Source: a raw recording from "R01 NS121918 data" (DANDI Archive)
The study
The archive describes the collection only as raw calcium imaging from freely moving animals. Mice explored a maze in sessions labelled before or after a manipulation; neither the manipulation nor the research question is stated. This is one recording of several.

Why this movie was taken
It is a 'pre manipulation' maze session from an adult male mouse (subject 793, age P245D), imaged in dorsal CA1 of the hippocampus with a head-mounted one-photon miniscope. GCaMP6s brightens as calcium rises in active cells. Left panel: fluorescence at fixed contrast, with a dark rim at the edge of the optical field. Right panel: local dF/F against each pixel's median in this clip, diffuse background change subtracted, lightly smoothed, dim pixels damped, from -0.4% (black) to +7.0% (white). Brain motion can outline vessels there; faint concentric rings are an artefact. The clip has 300 frames, 0 to 59.8 s, each averaging 5 raw frames (17497-18996 of 40033), about 0.2 s apart if the stated 25 Hz is right, which is uncertain. Pixels are binned 2x2; no motion or bleaching correction is stated. Scale is not recorded; the picture may be rotated or mirrored. No stimulus time, position or behaviour data are given. The excerpt was not chosen for its content and may be uneventful.

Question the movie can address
Where and when does local fluorescence change in this field during maze exploration, and which changes could reflect cell activity rather than motion or artefact?

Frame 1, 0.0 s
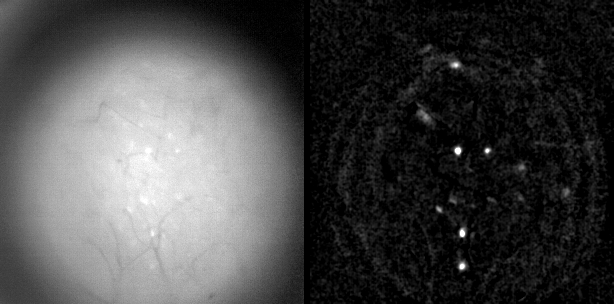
Dorsal CA1 is being watched from above while the mouse explores a maze. Its pyramidal cells form a thin, dense sheet, and in other work many of them are place cells that fire bursts in particular locations, with only a small share active at any moment. Spikes open voltage-gated calcium channels, and GCaMP6s converts the calcium entry into a brightening that typically takes a second or more to fade, so it reports recent bursts rather than single spikes. Interneurons may also contribute if they express the sensor. Without position data, the clip can show when cells become active, but not what they encode.

The network is sparsely active at this moment. About five compact, probably soma-sized spots stand well above their medians: two mid-field, one toward the upper rim and two near the branching vessels, most matching bright points in the raw fluorescence. Their calcium is probably raised by recent firing, though one frame cannot separate onset from decay. Other raw-bright cells between these groups barely exceed their medians, suggesting strong expression or steady calcium rather than a transient. The blurred, elongated patch beside a thin upper vessel is ambiguous: out-of-focus cells or neuropil, or vessel displacement by brain motion.

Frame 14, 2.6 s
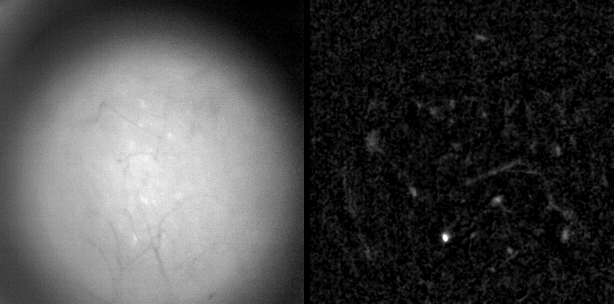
Activity passes from one small set of CA1 cells to another. The mid-field pair has largely lost its signal by 0.4 s. The two cells by the branching vessels sink to near baseline by 0.6 s and brighten again together at 0.8 s, as a cell further left flashes; the lower one then fades by 1.2 s and the upper one by 1.4 s. Their different declines suggest separate bursts with a common onset, by shared input or chance, more than one focus shift. Single cells flash at upper right at 1.4 s, upper centre at 1.6 s and mid-left at 2.0 s. At 2.6 s a compact cell is bright just left of the vessel fork, with a matching bright point in the raw fluorescence, so it has probably just fired a burst. Such turnover fits sparse CA1 coding, but without position it cannot be tied to place.

Several drops are faster than the slow GCaMP6s fading I described, so the labelled times may be too short. Blurred patches that come and go are possibly deeper cells or neuropil. Vessel outlines at 0.2 s and from 1.2 s indicate slight brain displacement; the long streak right of centre may be the same effect rather than an active process.

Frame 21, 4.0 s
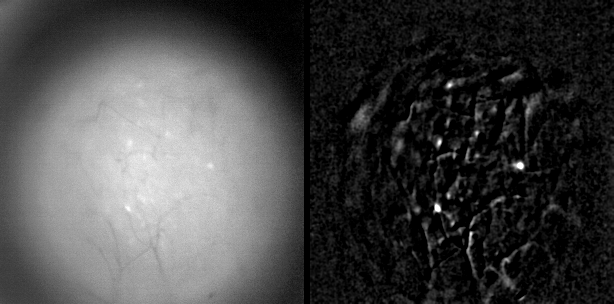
CA1 recruits a larger group of cells, mostly in succession. A cell right of the vessel fork flashes at 2.8 s, then at 3.2 s a strongly active cell appears in the upper right, rising about a quarter above its baseline in raw fluorescence, with faint lines running from its soma. Vessel outlines are weak then, so these could be calcium-filled dendrites. However, they have nearly gone at 3.4 s while the soma is almost as bright, so this reading rests on one frame. The soma is much dimmer by 3.6 s, when a cell nearer the upper rim lights up; by 3.8 s three more are bright, one left of the vessel fork with a tapering process. At 4.0 s another fires at mid-right, also visible in raw fluorescence.

The near-coincident onsets at 3.8 s could reflect shared input or chance overlap. The upper-right cell's rapid fading, without strong motion, again suggests the labelled times are too short. At 2.8–3.0 s and 4.0 s, brain displacement produces the vessel network, making the simultaneous dimming of cells at 4.0 s unreliable.

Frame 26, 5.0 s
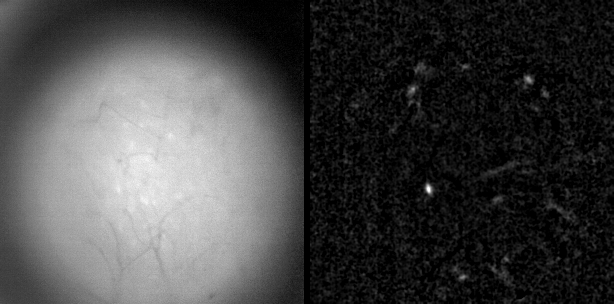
The earlier group of CA1 cells falls quiet and a different small set becomes active. The mid-field cell is no longer distinct by 4.2 s, the mid-right and upper cells are largely gone by 4.4 s, and the lower-left cell fades last. These staggered declines, finishing while vessel outlines persist, suggest calcium clearance after firing as well as brain movement. A cell beside the right vessel branch flashes at 4.4 s. After little somatic activity at 4.6 s, one near the upper rim and another between the lower vessels appear at 4.8 s, both much weaker by 5.0 s.

At 5.0 s a new mid-left cell lights up, matched in raw fluorescence. The brain has nearly returned to its usual position, so this is the most secure transient here, probably a burst. Changing blurred patches at upper left could be deeper cells or neuropil. The streak right of centre outlasts the vessel network, weakening my motion explanation; an out-of-focus process or local vascular change is possible.

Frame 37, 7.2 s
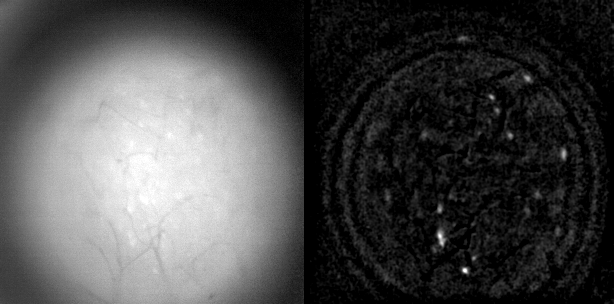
CA1 activity keeps turning over, with several strong single-cell transients. A cell near the upper rim lights up at 5.2 s as the mid-left cell falls silent, and at 5.4 s its raw fluorescence is about a quarter above baseline, much like the upper-right cell at 3.2 s, so it probably fired a vigorous burst. It is far weaker by 5.8 s, again quicker than typical GCaMP6s decay, although the brain has not moved much. A cell between the lower vessels stays bright from 5.4 to 5.8 s, as mid-field and mid-right cells join.

At 6.0 s vessel outlines reveal brain displacement, so the dimming then is uncertain. At 6.2–6.4 s three upper-right cells and an upper-left one are bright. As they fade, a cell beside the right vessel branch peaks at 6.6–6.8 s with a thin curved process, and another between the lower vessels flashes at 7.0 s; this staggered pattern favours separate firing over shared movement.

At 7.2 s the field brightens within one frame by about a tenth, almost equally from its centre toward its edge, which suits a change in light better than population synchrony, although widespread neuropil calcium is not excluded. Several compact spots also appear. The strongest, near the lower vessels, more likely include real transients.

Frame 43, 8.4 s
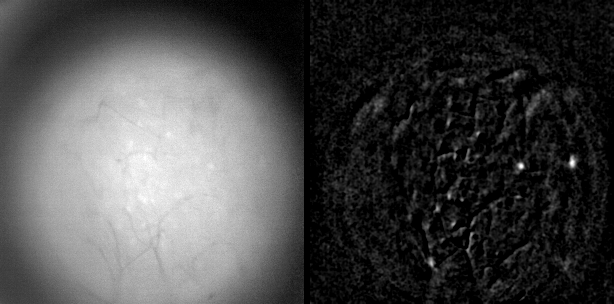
CA1 activity passes through another sequence of brief transients, with few cells active together. At 7.4 s the cell beside the right vessel branch lights up again, at the same place as at 6.6–6.8 s and with the same curved process, while most vessel outlines stay faint. The repeated pairing makes a calcium-filled dendrite more likely than a vessel edge. The process has nearly faded by 7.6 s while the soma remains, fitting faster clearance in a thin compartment or its signal falling into noise.

The cells by the lower vessels are much weaker by 7.6 s, as an upper-left pair appears; another upper-left cell and an upper-right one follow at 7.8 s. Somatic activity is low at 8.0 s, before a mid-right cell fires strongly at 8.2 s. It stays bright, with a raw match, despite brain displacement at 8.4 s, so its transient is secure. A cell near the right rim joins it, whereas the spot on the lower-left vessel could be motion.

The background brightening holds from 7.2 to 8.2 s, outlasting most of the spots seen at its onset, which further weakens a synchronous-population explanation.

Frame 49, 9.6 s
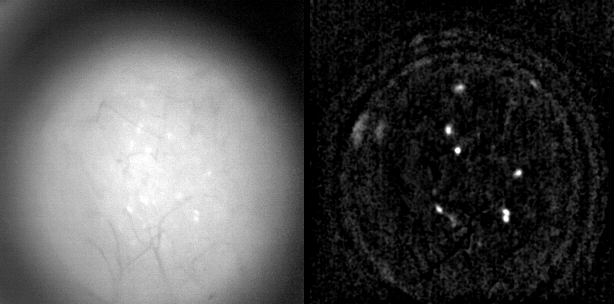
CA1 goes from sparse, sequential firing to a cluster of near-coincident transients. The mid-right cell is dim at 8.6 s, when a neighbour just below it shows, and is bright again at 8.8–9.0 s. Displacement is similar throughout, so the cell probably fired twice and the two spots are separate cells. Its signal then drops abruptly by 9.2 s. A cell near the upper rim peaks at 9.0–9.2 s and fades as a mid-field cell fires at 9.4 s.

By 9.6 s about seven cells are bright. One is the mid-field cell seen at 0.0 s; another is the cell left of the vessel fork, which showed a tapering process at 3.8 s and shows it again now, so a dendrite is likely. Most of the seven have raw matches and vessel outlines are weak, making this firmer evidence for co-activity than 7.2 s. Shared input or chance overlap could explain it; the background is again a few per cent brighter. The mid-right spot is now the neighbour seen at 8.6 s.

The spot on the lower-left vessel faded by 8.8 s while vessel outlines persisted, so my motion explanation is weaker; a brief cell transient is possible.

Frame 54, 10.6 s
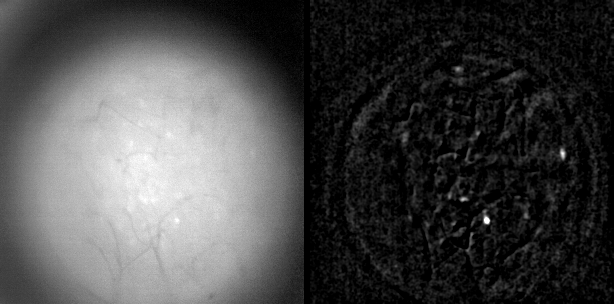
The co-active CA1 group breaks up cell by cell, and firing moves to other cells. By 9.8 s the lower mid-field cell, the mid-right cell and the touching pair have lost most of their signal, while the upper mid-field cell and the one left of the vessel fork stay bright into a second frame. Such unequal declines with little brain movement argue against a focus shift and suggest overlapping, separately timed bursts. The short process disappears by 10.0 s, before its soma, again fitting faster dendritic clearance or a signal lost in noise.

Near the upper rim several spots rise from 10.0 to 10.2 s, as an upper-right cell flashes. At 10.4 s a broad oval lights up at upper left, probably an out-of-focus cell or overlapping cells.

At 10.6 s brain displacement outlines the vessels, so the weak central marks are unreliable. The cell just right of the fork is strong and matched in raw fluorescence, so it has probably fired; the right-rim spot is less certain.

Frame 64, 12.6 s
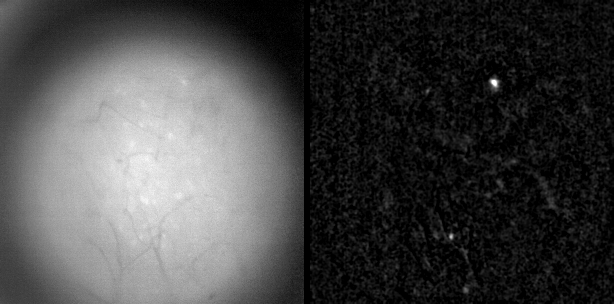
CA1 firing keeps passing between small groups of cells, and one cell now shows a more complete calcium decline. A lower-right cell flashes at 10.8–11.0 s as the cell right of the vessel fork fades. A small central spot I doubted at 10.6 s lasts to 11.2 s while the vessel outlines fade, so it was probably a real transient. A mid-left oval, probably an out-of-focus cell, is bright at 11.6–11.8 s, weaker at 12.0 s, faint at 12.2 s and almost gone by 12.6 s. Vessel outlines rise and fall during this decline, so calcium clearance explains it better than motion.

At 12.0 s the cell by the right vessel branch that fired at 6.6 and 7.4 s brightens again with its process. Both persist at 12.2 s, further supporting a calcium-filled dendrite. An upper-left cell lights up alongside it, and at 12.4 s another flashes next to the fork.

By 12.6 s most have faded and the brain is nearly still; one upper cell, matched in raw fluorescence, has probably just fired a strong burst. The right-rim spot I doubted persisted to 11.2 s as the vessel outlines faded, making a real transient more likely.

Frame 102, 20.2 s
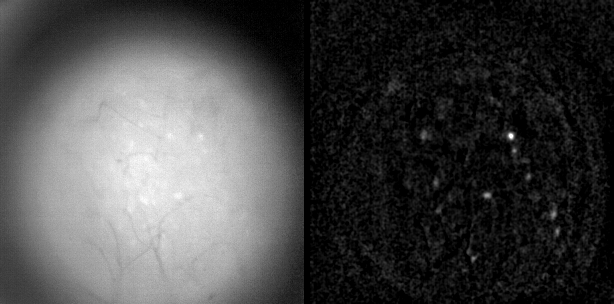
CA1 goes on activating different cells in turn, two of them with exceptionally large calcium rises. The upper cell is lost by 13.0 s, when a cell near the upper rim and one left of the vessel fork light up. At 13.4 s the cell by the right vessel branch fires again with its process, as one beside the fork peaks strongly. Almost nothing stands out at 14.0–14.2 s.

At 15.2 s an upper-left cell rises about 28% above baseline in raw fluorescence, the largest so far, probably in a vigorous burst. Its signal falls to about half at 15.4 s and a fifth at 15.6 s, and is near baseline by 16.0 s. With little brain movement, such a graded decline fits calcium clearance, but halving in one frame is quick for GCaMP6s and again suggests the labelled times are too short.

The cell near the upper rim, the same site as at 9.0 and 13.0 s, fires at 14.8–15.2 s, is silent from 15.6 s, and returns far brighter at 17.6 s before vanishing by 18.0 s: separate bursts of very different size.

At 19.8–20.2 s the process-bearing cell is active once more, and an upper-right cell with a raw match brightens. The fainter spots along the right side may be co-active cells, but are less certain.

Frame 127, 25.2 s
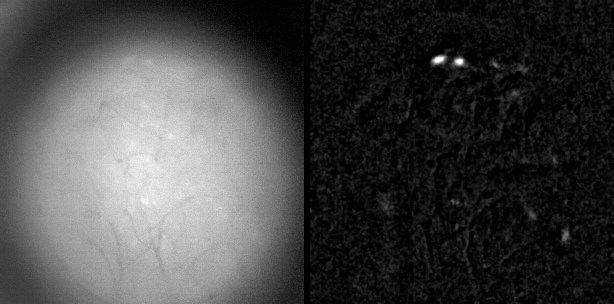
CA1 keeps switching between small sets of active cells, and several of them return. At 20.6–20.8 s a cell between the lower vessels, with haze around it, and one just below the fork are the strongest; both are much weaker by 21.0 s. The process-bearing cell by the right vessel branch, active at 20.2 s, peaks again at 20.8 s with its thin process, then fades in steps until 21.6 s and is gone by 21.8 s. That slower fade fits prolonged firing or calcium clearance better than a sudden loss of focus.

An upper-left cell bursts at 21.4 s, is absent from 21.8 s, and returns more weakly at the same place at 24.4 s beside a fainter neighbour, with the brain nearly still.

At 22.8 s an upper-right cell and two central cells are strong despite brain displacement; the right central one stays bright to 23.4 s as the outlines fade, so it is the more secure. Another upper-right cell shows at 23.4–23.6 s, fades by 24.0 s and brightens again at 24.4 s, probably two bursts.

Two neighbouring cells near the upper rim are very bright at 25.0–25.2 s. They probably burst close together, by shared input or chance; weak vessel outlines leave a small motion contribution possible.

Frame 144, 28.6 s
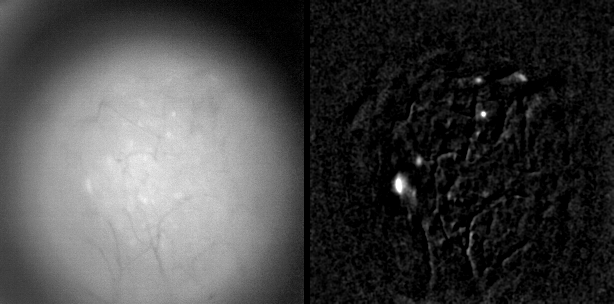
CA1 falls almost silent, then recruits a new set of cells. The pair near the upper rim dims by 25.4 s, and at 25.6 s another upper cell, two mid-upper cells and one by the lower vessels are bright. Brain displacement hides most activity at 25.8 s. At 26.0 s, with the brain nearly still, the right member of the rim pair is bright again without its partner, so it probably fired anew; it is faint by 26.4 s.

A mid-left oval and an upper-right cell are active at 26.4 s. At 26.6 s the process-bearing cell by the right vessel branch and two small spots close to it light up together, and most are lost by 26.8 s. At 27.2–27.4 s only blurred upper-left patches remain, a real lull in detectable bursts because motion is minimal.

At 28.0 s several central cells and one by the lower vessels brighten. Two central cells stay strong at 28.2 s, the upper with a clear raw match, as the process-bearing cell joins. By 28.6 s these have faded, and a mid-left cell and an upper cell are bright despite displacement, both with raw matches. Each lies too far from its 26.4 s counterpart for the small vessel shifts to explain, so neighbours probably fired rather than the same cells again.

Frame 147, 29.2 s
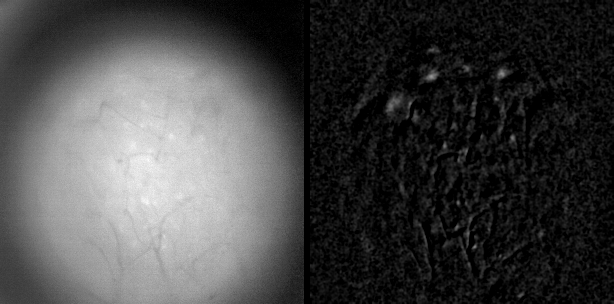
CA1's mid-left burst winds down as weaker activity shifts to the upper part of the field. The mid-left cell is still clear at 28.8 s with the brain nearly still, faint by 29.0 s and barely visible by 29.2 s. This graded decline supports calcium clearance after a real burst, though again quickly for GCaMP6s. The haze beside it fades too, which fits a process of the same cell or a co-active neighbour. The upper cell loses most of its signal by 28.8 s, so its transient was briefer or already ending.

At 29.0 s an oval near the upper rim and two blurred upper-left patches brighten. By 29.2 s the oval has dimmed, the patch left of the vessel has broadened, and another patch has appeared at upper right. These unequal changes suggest separately active, out-of-focus cells or neuropil. However, vessel outlines are returning and clear raw matches are lacking, so brain displacement may contribute, especially beside the upper-left vessel.

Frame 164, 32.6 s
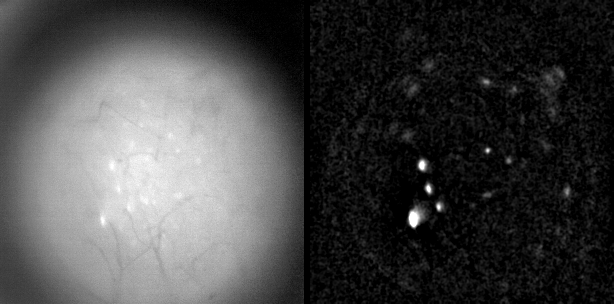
CA1 moves from scattered single-cell firing to a tight group of four strongly active neighbours. The right member of the earlier rim pair fires again at 29.8–30.0 s and is nearly gone by 30.2 s. A right-side cell is bright at 30.4 and 30.8 s, and at 30.6 s the process-bearing cell and one beside the fork fire between its peaks. At 31.2 s an upper-left cell and two upper-right neighbours are bright; by 31.4 s these weaken as a cell right of the vessel fork peaks with a raw match. At 32.0 s little remains except a broad lower-left patch, perhaps an out-of-focus cell, and a spot by the fork; faint arcs along the left rim are more likely optical.

The group builds in steps. Its uppermost member is already strong at 32.4 s, with three central cells, and the other three join at 32.6 s. All have raw matches and the brain is nearly still, making this the most secure co-activity so far. Shared input could contribute, though neighbouring CA1 place cells are no more alike in their firing fields than distant ones [PMC12933062], so chance remains possible. Haze beside the strongest could be dendrites, an out-of-focus neighbour or scattered light. The dark surround is probably from background subtraction, not evidence of inhibition.

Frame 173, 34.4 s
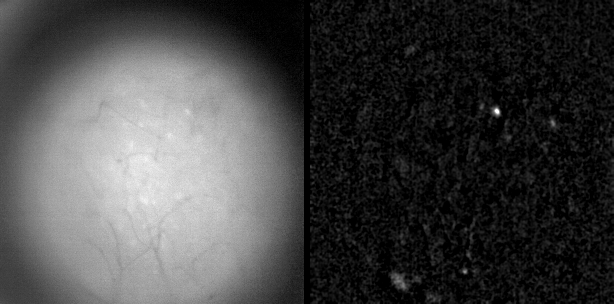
CA1's mid-left group breaks up within about a second, two of its members after a second burst, and firing returns to scattered single cells. At 32.8 s three of the four neighbours dim sharply while the strongest stays bright; it too is nearly lost by 33.2 s. At 33.2–33.4 s the middle two brighten again at the same places, one as strongly as before, alongside an intense upper-left cell. A new rise in two of four neighbours, with the other pair quiet, shows separately timed bursts, not a shared optical change. Displacement clouds 33.6 s, but all four are absent at 33.8 s with the brain nearly still, so their calcium has probably cleared.

A cell near the upper rim, faint at 32.6 s, stays strong from 32.8 to 33.2 s despite displacement, so it probably burst. A central cell that was fading at 32.6 s brightens again at the same place at 33.8 s; it is the right-hand cell of the mid-field pair at 0.0 s. The lower-vessel cell from 0.0 s is bright then too. Another central cell follows at 34.0 s, and the upper-right cell peaks at 34.2 s and is still bright at 34.4 s, the last two with raw matches. The broad lower-left patch, back from 34.0 s, is probably an out-of-focus cell.

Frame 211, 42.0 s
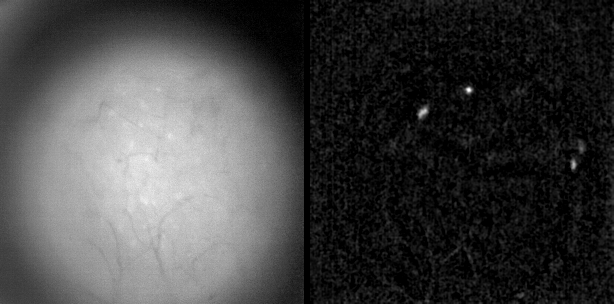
CA1 firing spreads from a few cells to a broader group, then narrows again to scattered cells. The upper-right cell is quiet by 35.6 s, when two upper-left cells are active. At 36.4–36.6 s a cell beside the fork bursts strongly, and at 37.0 s one just above the central vessel loop has a clear raw match. It lies a few pixels from the mid-field cell of 0.0 and 9.6 s, so it is probably a neighbour.

At 38.2 s about eight spots are bright with little brain movement, mostly in the upper field; the strongest, beside the right lower vessel branch, has an obvious raw match. Shared input could contribute, but their unequal brightness also suits overlapping, separately timed bursts. One upper-left cell fires vigorously from 38.8 to 39.4 s; as it fades, a second upper-left cell stays bright from 39.6 to 40.4 s, an unusually long transient that suggests sustained or repeated bursts.

Brain displacement could hide weak activity at 40.6–40.8 s. A cell at the top of the loop is strong at 41.0–41.4 s, and an upper cell bursts at 41.4 s and is already fading at 42.0 s. The upper-left spot at 42.0 s lies slightly away from the 39.4 s one, so a neighbour is likelier than a lingering signal. The right-rim pair is less certain.

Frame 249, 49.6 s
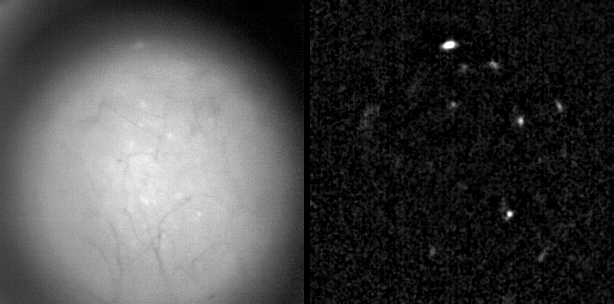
CA1 keeps handing activity from cell to cell, reaches one of its clearest co-active groups at 47.8 s, and ends with a very large calcium rise near the upper rim. An upper cell is intensely bright from 42.4 to 42.8 s. Brain displacement comes and goes, strongest at 43.6 s, and could hide weak signals. Strong cells with raw matches still stand out: two on the right at 44.6 s, the lower with a short tail that could be a dendrite, then at 45.6 s one above the central vessel loop together with the process-bearing cell by the right branch. The brain is nearly still from 46.0 to 46.8 s and few cells stand out, so that lull is real. A cell right of the fork is bright at 47.0–47.2 s.

At 47.8 s about seven cells from the upper field to the lower vessels are bright with the brain almost motionless. Three of them remain strong at 48.0 s and the others fade unequally, which suggests overlapping bursts with separate timing.

The cell near the upper rim is modestly active from 48.4 to 48.8 s, silent at 49.2–49.4 s, then very bright at 49.6 s at the same place. That gap points to a new, stronger burst rather than continued firing. Several cells are active alongside it, most securely one right of the right vessel branch; shared input or chance overlap remains possible.

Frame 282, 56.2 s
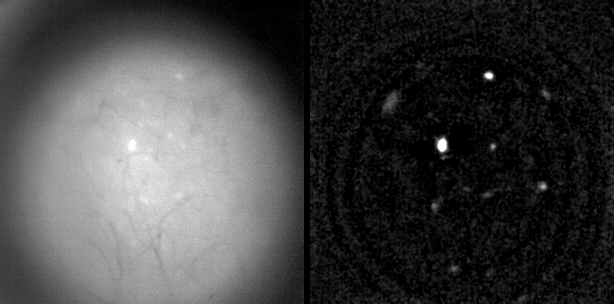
CA1 keeps passing activity between cells, through one near-lull, and ends with a very large calcium rise. The cell near the upper rim is silent by 50.8 s, when a right-rim cell and one left of the lower vessel fork are active. At 51.8 s the recurring upper-right cell stands out in raw fluorescence despite brain displacement. A different cell, at upper left, flashes very brightly at 52.2 s. By 52.8 s, with the brain steadier, two central cells are bright, too far from the 51.8 s cell to be the same one shifted.

Only a lower-right cell is strong at 54.0 s, with little motion to hide others. At 55.0 s the rim cell, the mid-field cell of 0.0 and 9.6 s, a companion beside it above the central vessel loop and several right-side cells are bright together. The cell left of the fork is active with its tail, as it was at 9.6 s, so this pairing with the mid-field cell has recurred; shared input or chance could produce it.

Most fade by 55.4 s. The upper cell that burst at 5.4 s is strong from 55.6 to 56.2 s. At 56.2 s the companion above the loop, silent since 55.4 s, becomes intensely bright within one frame, so a second burst fits better than a gradual build-up.

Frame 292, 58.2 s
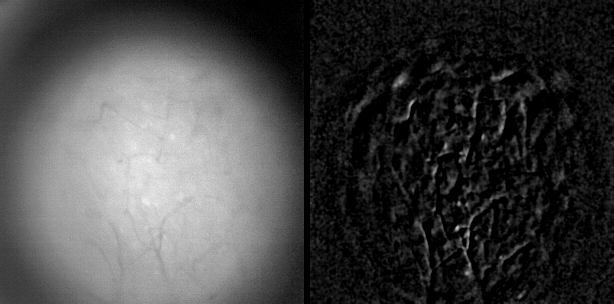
CA1's large burst above the central vessel loop dies away, and the same cell then probably fires again. Its signal stays high from 56.2 to 56.4 s and shrinks through 56.6 and 56.8 s with the brain nearly still; it is faint at 57.0 s and gone by 57.2 s, which fits calcium clearance. At 57.8 s it brightens again at the same place, with a raw match, while vessel outlines are still weak.

Below the loop, a cell is strong at 56.6 and 56.8 s. A neighbour touching it appears at 56.8 s, is clear at 57.0–57.2 s and peaks at 57.4 s after the first has fallen silent, so these are two separately timed cells. A mid-left cell and an upper cell also fire briefly, leaving a near-lull at 57.2 s. At 57.4 s an upper central cell and a right-central cell join the lower neighbour with clear signals despite slight displacement; by 57.6 s all three are much weaker.

By 58.2 s strong brain displacement, the largest of the clip, outlines the vessels, so the apparent loss of cell activity is unreliable.

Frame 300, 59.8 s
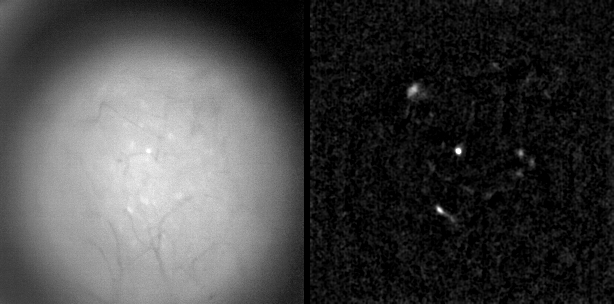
CA1 falls almost silent, then rebuilds activity with cells it has used before. At 58.4 s the brain is nearly still and no central cell stands out, so the losses at 58.2 s were real, including the renewed signal above the central vessel loop. An upper-left oval outlasts the vessel outlines, so it is probably an out-of-focus cell rather than motion.

Two right-central cells burst at 58.8 s, and both are much weaker by 59.0 s. After another near-lull at 59.2 s, the mid-field cell just above the loop, last seen at 55.0 s, is intensely bright by 59.6 s, with a touching companion. The weaker neighbour to its left is the cell that burst at 56.2 s. By 59.8 s only the strongest of the three remains, with an obvious raw match, which suggests separately timed bursts.

The cell left of the vessel fork is now active at the same place as at 55.2 s, with its tail again, which favours a dendrite. It therefore joins the mid-field cell as it did at 9.6 and 55.0 s. An upper-left cell and weaker right-side cells are active too, perhaps through shared input.

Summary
Dorsal CA1 worked as a sparse network, with small, changing sets of cells briefly raising their calcium, probably after bursts. Near-lulls, as at 14.2, 27.4, 46.4 and 59.2 s, alternated with larger groups: about seven cells at 9.6 s, four neighbours at 32.6 s, about eight at 38.2 s and about seven at 47.8 and 55.0 s. Group members usually rose or faded separately, and the number of active cells varied no more than expected if each fired independently, so chance overlap could account for most grouping. Single cells gave very large raw rises, about 20–28% at 3.2, 5.4, 15.2, 17.6, 32.6 and 55.6 s.

Many cells returned at the same place. The cell by the right vessel branch fired more than ten times, and cells near the upper rim and at upper right several times each. Brain displacement repeatedly hid weak activity, notably at 4.0, 43.6 and 58.2 s. In other work many CA1 pyramidal cells are place cells, but this clip cannot show that.

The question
Partly answered. Local fluorescence changed throughout the clip, mainly as compact spots from the upper rim to the lower vessels and across the right side. Cell activity is most credible where a compact spot returns to the same place, fades separately from its neighbours and appears with the brain nearly still: 5.0, 32.6, 47.8, 55.0, 56.2–56.8 and 59.8 s. A raw match helps, but both panels come from the same recording, so it is not independent evidence. Vessel-shaped networks, as at 8.4 s, reflect motion, and rim arcs are optical. The brightening at 7.2–8.2 s, about a tenth and nearly uniform across the field, is probably a light change, though widespread neuropil calcium is not excluded. Some blurred patches at the edges stay ambiguous. Timing is relative because the frame rate is uncertain, and no link to maze behaviour can be tested.

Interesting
1. The mid-field cell just above the loop was active four times, at 0.0, 9.4–9.6, 55.0–55.2 and 59.6–59.8 s, and each time the cell left of the fork was active too, though weakly at 0.0 s. They overlapped in six frames; shifting one record in time gave at most four. I am confident of the sites, but the pair was picked after the fact from thousands, so a revisited place, shared input and chance all remain open. Whole-session traces aligned to position and compared with shuffles would test it.

2. Transients lose about half their signal in one labelled 0.2 s frame, and do so in two other recordings of this collection as well. Reported mean GCaMP6s half-decays in mouse cortex run from about 0.36 to 1.8 s [PMC4177405]. The labelled times may therefore be too short; focus shifts are a poor explanation because cells fade one by one. The pattern is clear; the cause is uncertain. Camera timestamps would settle it.

3. Two cells repeatedly show a process: the one by the right vessel branch, with a curved process at 6.6, 7.4, 12.0, 13.4, 20.8, 30.6 and 45.6 s, and the one left of the fork, with a tail at 3.8, 9.6, 55.2 and 59.8 s. Each process reappears in the same place and brightens with its soma, which favours a calcium-filled dendrite over a vessel edge, with fairly high confidence. Two-photon imaging with reconstruction and interneuron markers could confirm it and identify the cell types.

